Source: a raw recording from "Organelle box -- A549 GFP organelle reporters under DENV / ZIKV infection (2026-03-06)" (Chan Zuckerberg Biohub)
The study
Live A549 human lung adenocarcinoma cells, each well carrying one GFP-tagged organelle marker, were imaged in 3D every 6 h on a spinning-disk confocal: two uninfected wells, one Dengue-infected and one Zika-infected.

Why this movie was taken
It is one of 17 uninfected control fields (wells A3 and B3) for the VPS35 marker; this one is from well B3, and no virus was added. Left panel: GFP-tagged VPS35, a marker for retromer / endosomes, as a maximum projection that may not span the whole cell depth, shown with gamma 0.7 and fixed contrast; the brightest parts can saturate. Right panel: label-free phase of the same field, one plane, reconstructed from brightfield. Scale 0.353 µm per pixel. There are only 4 frames, at 0, 6, 12 and 18 h after the first, so cells can move, divide or detach unseen between them. There is no separate nuclear or infection channel, and no correction for bleaching, drift or focus. Fields of one well may overlap and are not independent replicates. The field was not chosen for any event.

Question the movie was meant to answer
How do the VPS35 signal and the cells' number, shape and arrangement compare across 18 h without virus, as a reference for the infected wells?

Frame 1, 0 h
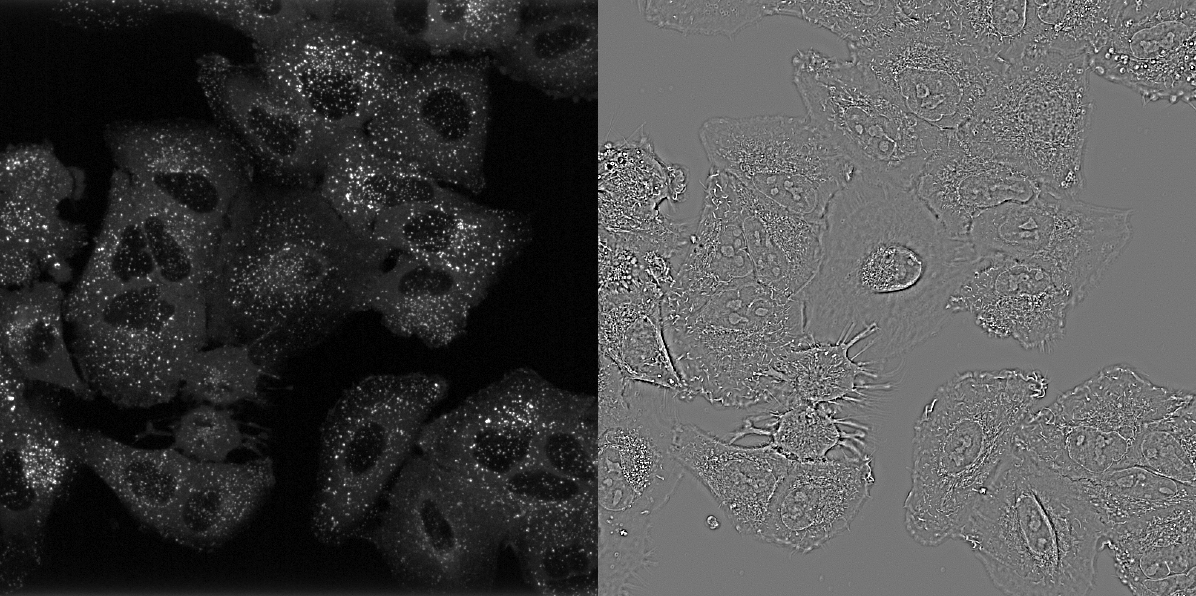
These A549 cells, an epithelial line from lung adenocarcinoma, are sorting endocytosed membrane proteins, and VPS35-GFP reports where part of that sorting happens. From other work, VPS35 is the scaffold of retromer, with VPS26 and VPS29; Rab7 and sorting nexins recruit it from the cytosol onto endosomes, where it helps rescue receptors and transporters from lysosomal degradation and return them to the Golgi or cell surface. Dengue and Zika enter by endocytosis and remodel host membranes, so this virus-free field shows how much the compartment and the cells vary on their own over 18 h.

At the start, VPS35 sits in both expected pools: discrete endosomal puncta throughout the cytoplasm and a diffuse cytosolic haze, which nuclei largely exclude. Puncta over nuclei probably lie above or below them, merged by projection. Several cells gather their brightest endosomes beside the nucleus, probably through dynein-driven transport, while neighbours keep them dispersed, so the population is already heterogeneous.

Most cells are spread in cohesive islands with free substrate to move into. Two small, compact neighbours bristle with thin fibres, probably sister cells respreading after mitosis, although the division itself was not seen and retraction under stress is possible.

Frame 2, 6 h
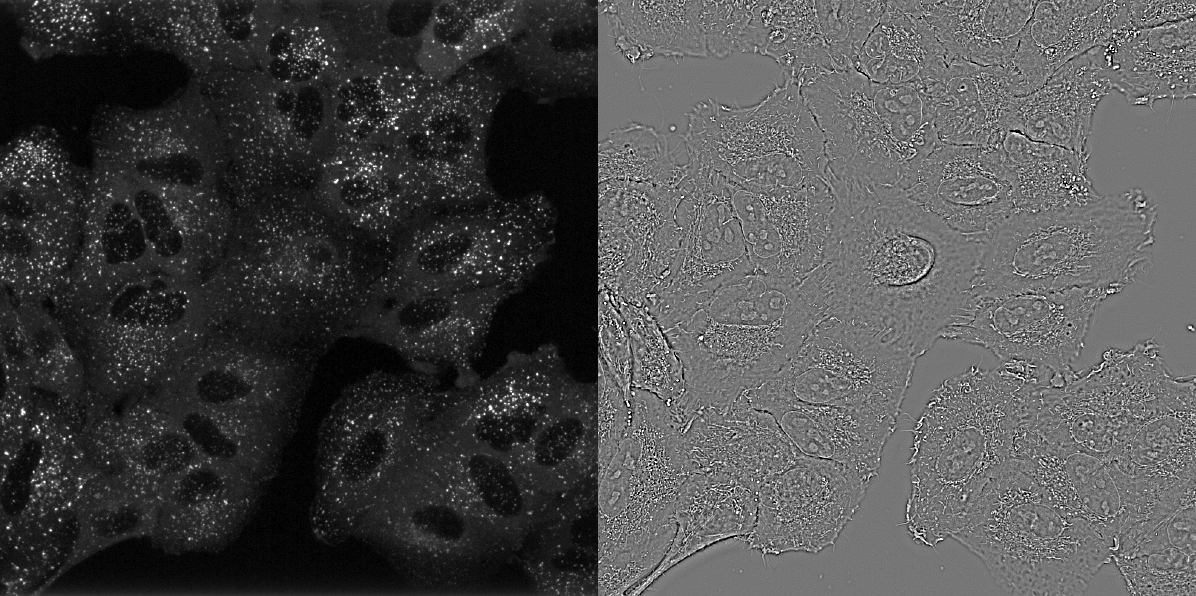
The two compact cells have respread and joined the sheet, closing the gap between the neighbouring groups. Both are now broad and flat, their fibres are gone, and each shows a clear oval nucleus with nucleoli. This fits daughters respreading after mitosis, which in other cells run along retraction fibres (PMC7614879), but interphase cells that lose adhesion also leave such fibres (PMC10165398), so recovery from a retraction stays open. Spreading probably used new integrin adhesions and actin-driven lamellipodia.

As these cells flattened, their fine central VPS35 puncta spread out around the nuclei, and the nuclei now stand out from the cytosolic haze. Thinning of the cells could produce much of this without any change in retromer recruitment.

The spreading is general. Thick, ruffled cells at the left margin have also flattened against their neighbours, and free substrate has roughly halved, from about 28% to 15% of the field. Only a narrow channel now separates the lower-right group from the central cells. VPS35 stays punctate throughout, with no clear field-wide change in abundance. One cell in the left group keeps its endosomes on the side of its nucleus where they already lay at 0 h, while a cell at the left margin has probably loosened its dense perinuclear cluster, so uninfected cells differ in how stable this arrangement is.

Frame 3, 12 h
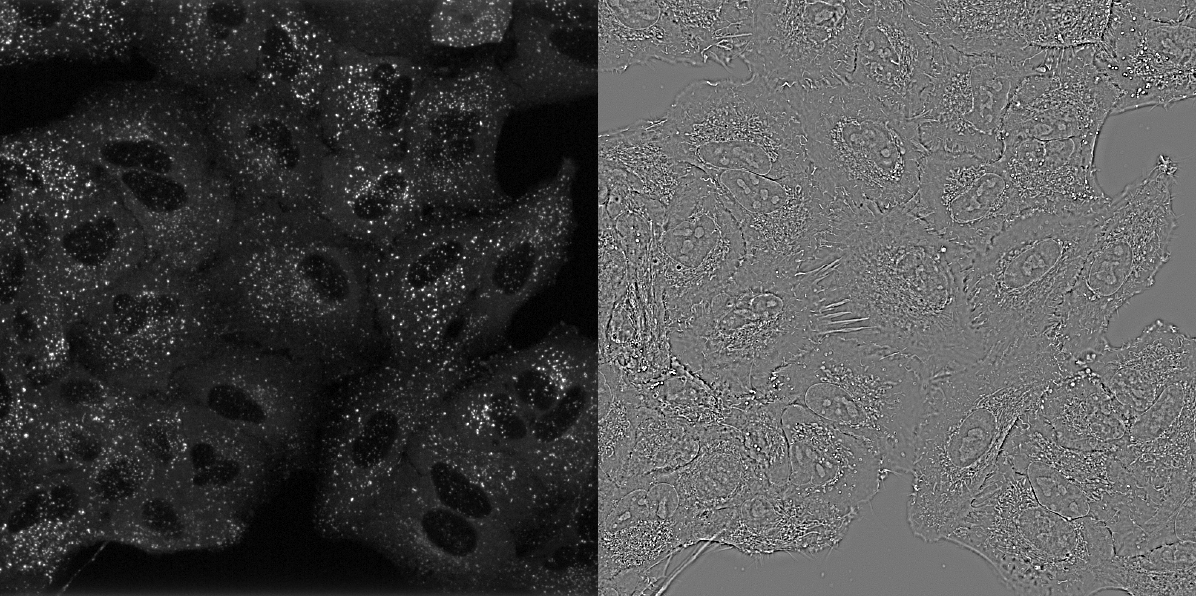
The islands are merging into one sheet. The lower-right group now meets the central cells, and free substrate has fallen from about 15% to 9% of the field, leaving a notch below, a bay at the right and a slit at the upper left. Migration and spreading are probably doing most of this, although unseen divisions may contribute. At the upper edge, a cell with about twice the usual cytosolic VPS35 haze, well spread at 6 h, has drawn into a compact block; fibres at its margin suggest retraction, and its nucleus is no longer clear. It could be contracting or near mitosis, but no mitotic figure is resolved and the field edge cuts it off.

One edge cell has drawn out a pointed protrusion into the bay. Its dim VPS35 puncta suggest it is the lower of the two former edge cells, moved around its neighbour, which keeps brighter ones, but 6 h is too long to be sure. Straight parallel fibres, about 10 to 20 µm long, between two central cells suggest tension, as stress fibres or retraction fibres.

The broad central cell, whose nucleus was indistinct at 6 h, now has a clear oval one. Its fine endosomes lie on the same side as before, so the cell body has probably flattened rather than moved them. Elsewhere some cells keep perinuclear clusters while others stay dispersed, with no shared shift as contacts increase.

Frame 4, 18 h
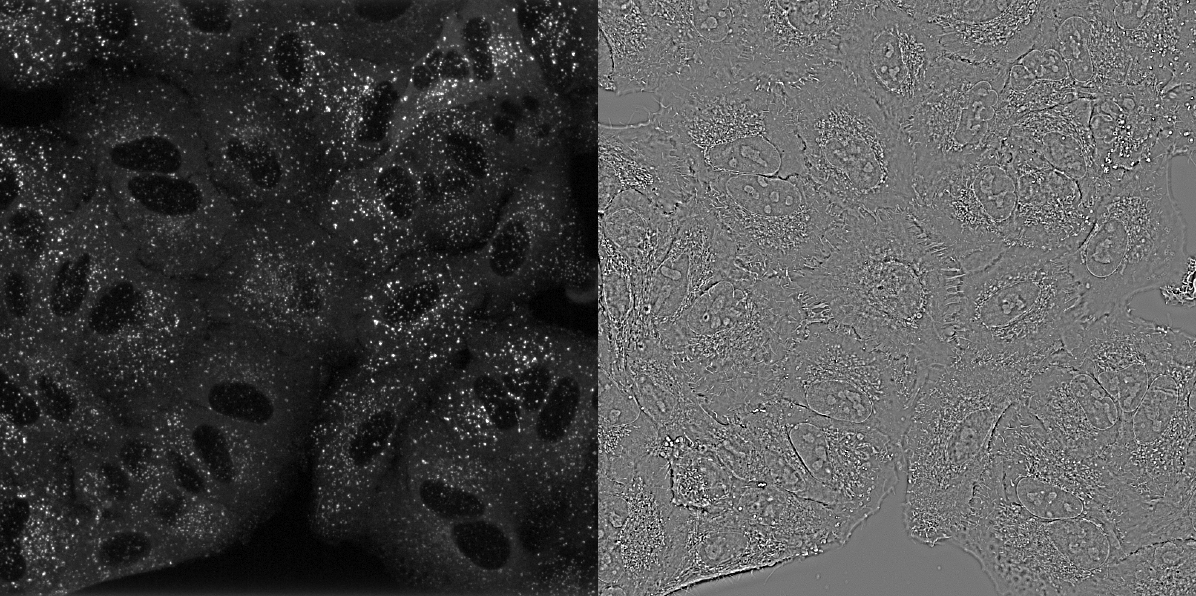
The cells are consolidating the sheet, and free substrate falls from about 9% to 4-5% of the field. At the bay, the pointed edge cell has replaced its spike with a broad lamella, probably as actin-driven spreading widened along its free margin. The bay also closes from above, where a cell loaded with refractile vesicles appears to have advanced to meet it. The edge cell's dim puncta and its neighbour's brighter ones persist, supporting the identities proposed at 12 h.

At the upper right, cytoplasm with strong VPS35 haze now spreads between neighbours, reaching down as a slender wedge. It is probably the compact bright cell of 12 h respread, or its progeny, since two nuclei, one deeply lobed, now lie in the bright region. Division, a binucleate cell and overlapping neighbours cannot be separated. A compact, granular body with weak VPS35 lies in the remaining gap; it could be a rounded or dying cell, or debris.

The central cell's long fibres have given way to fringes of roughly 5 to 8 µm, while those on its other side are clearer than before. Fine puncta cover its nucleus again, through thickening or endosomes moving over it, but the sharp dome has not returned. A nearby cell has partly dispersed its perinuclear endosome cluster.

Thus, without virus, over 18 h the cells rearrange and close gaps and some endosome clusters form and loosen, while VPS35 stays punctate with no obvious field-wide gain or loss.

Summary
A549 cells sort endocytosed cargo through endosomes where retromer assembles. VPS35-GFP marks that compartment as puncta above a cytosolic pool. In other work, retromer returns receptors and transporters to the Golgi or cell surface. At 0 h the cells formed islands, with endosomes clustered beside the nucleus in some and dispersed in others. The largest closure came by 6 h: two compact cells with fibres flattened into the sheet, consistent with respreading after an unseen division or a retraction, ruffled cells at the margin flattened too, and free substrate halved. Between 6 and 12 h the last separate group joined, probably through migration and spreading, with possible growth, while one upper cell drew in and its nucleus became unclear. By 18 h that cell or its progeny had probably respread, an edge cell had replaced its pointed protrusion with a broad lamella, and only a lower notch and small gaps at the right and upper left remained. Some endosome clusters loosened while others held their place, without a shared shift. Retromer thus stayed on endosomes while cell shape and contacts changed, although these images show its location, not cargo sorting.

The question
Partly. VPS35 remains punctate with a cytosolic haze in all four frames. Its mean level per cell-covered area stays within about 4% and puncta density between 5.2 and 5.7 per 100 µm², so there is no clear field-wide gain or loss; modest changes could be hidden by bleaching, focus, cell thickness or saturation. One field from the same well and one from the other uninfected well were similarly steady. Arrangement is answered best: free substrate falls from about 28% to 15%, 9% and 4-5% of the field. Shape changes most clearly between 0 and 6 h in the compact cells, then at the upper and bay edges. Nuclei in view rise from roughly 30 to 40 by eye, but division and entry from outside cannot be separated. No infected field was compared here.

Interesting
1. Neighbouring cells differ in the brightness of their endosomes: the central cell's puncta stay at roughly half to three-quarters the median brightness of an edge neighbour's in every frame, while their apparent width, near the pixel limit, is similar. This could reflect reporter level, endosome maturation or cargo load. The difference is fairly sure, the cause unknown. Test by measuring puncta in 3D at higher resolution with EEA1, Rab7 and endogenous VPS35 staining.

2. The central cell has a granular, sharply rimmed dome over its nuclear region at 0 and 6 h, but a flatter one from 12 h. Similar domes occur in other uninfected fields, which favours a thick cell body flattening over an overlying or engulfed cell. The change is clear, its identity uncertain. Test with frequent z-stacks and membrane and nuclear dyes.

3. Fibres of about 10 to 20 µm at one border of the central cell at 12 h become fringes of 5 to 8 µm by 18 h, while the opposite border carries fringes from 6 h onward, perhaps as tension or adhesion to neighbours is remodelled. Confidence is moderate for the change, low for the mechanism. Test with live actin, paxillin and E-cadherin reporters and myosin inhibition.

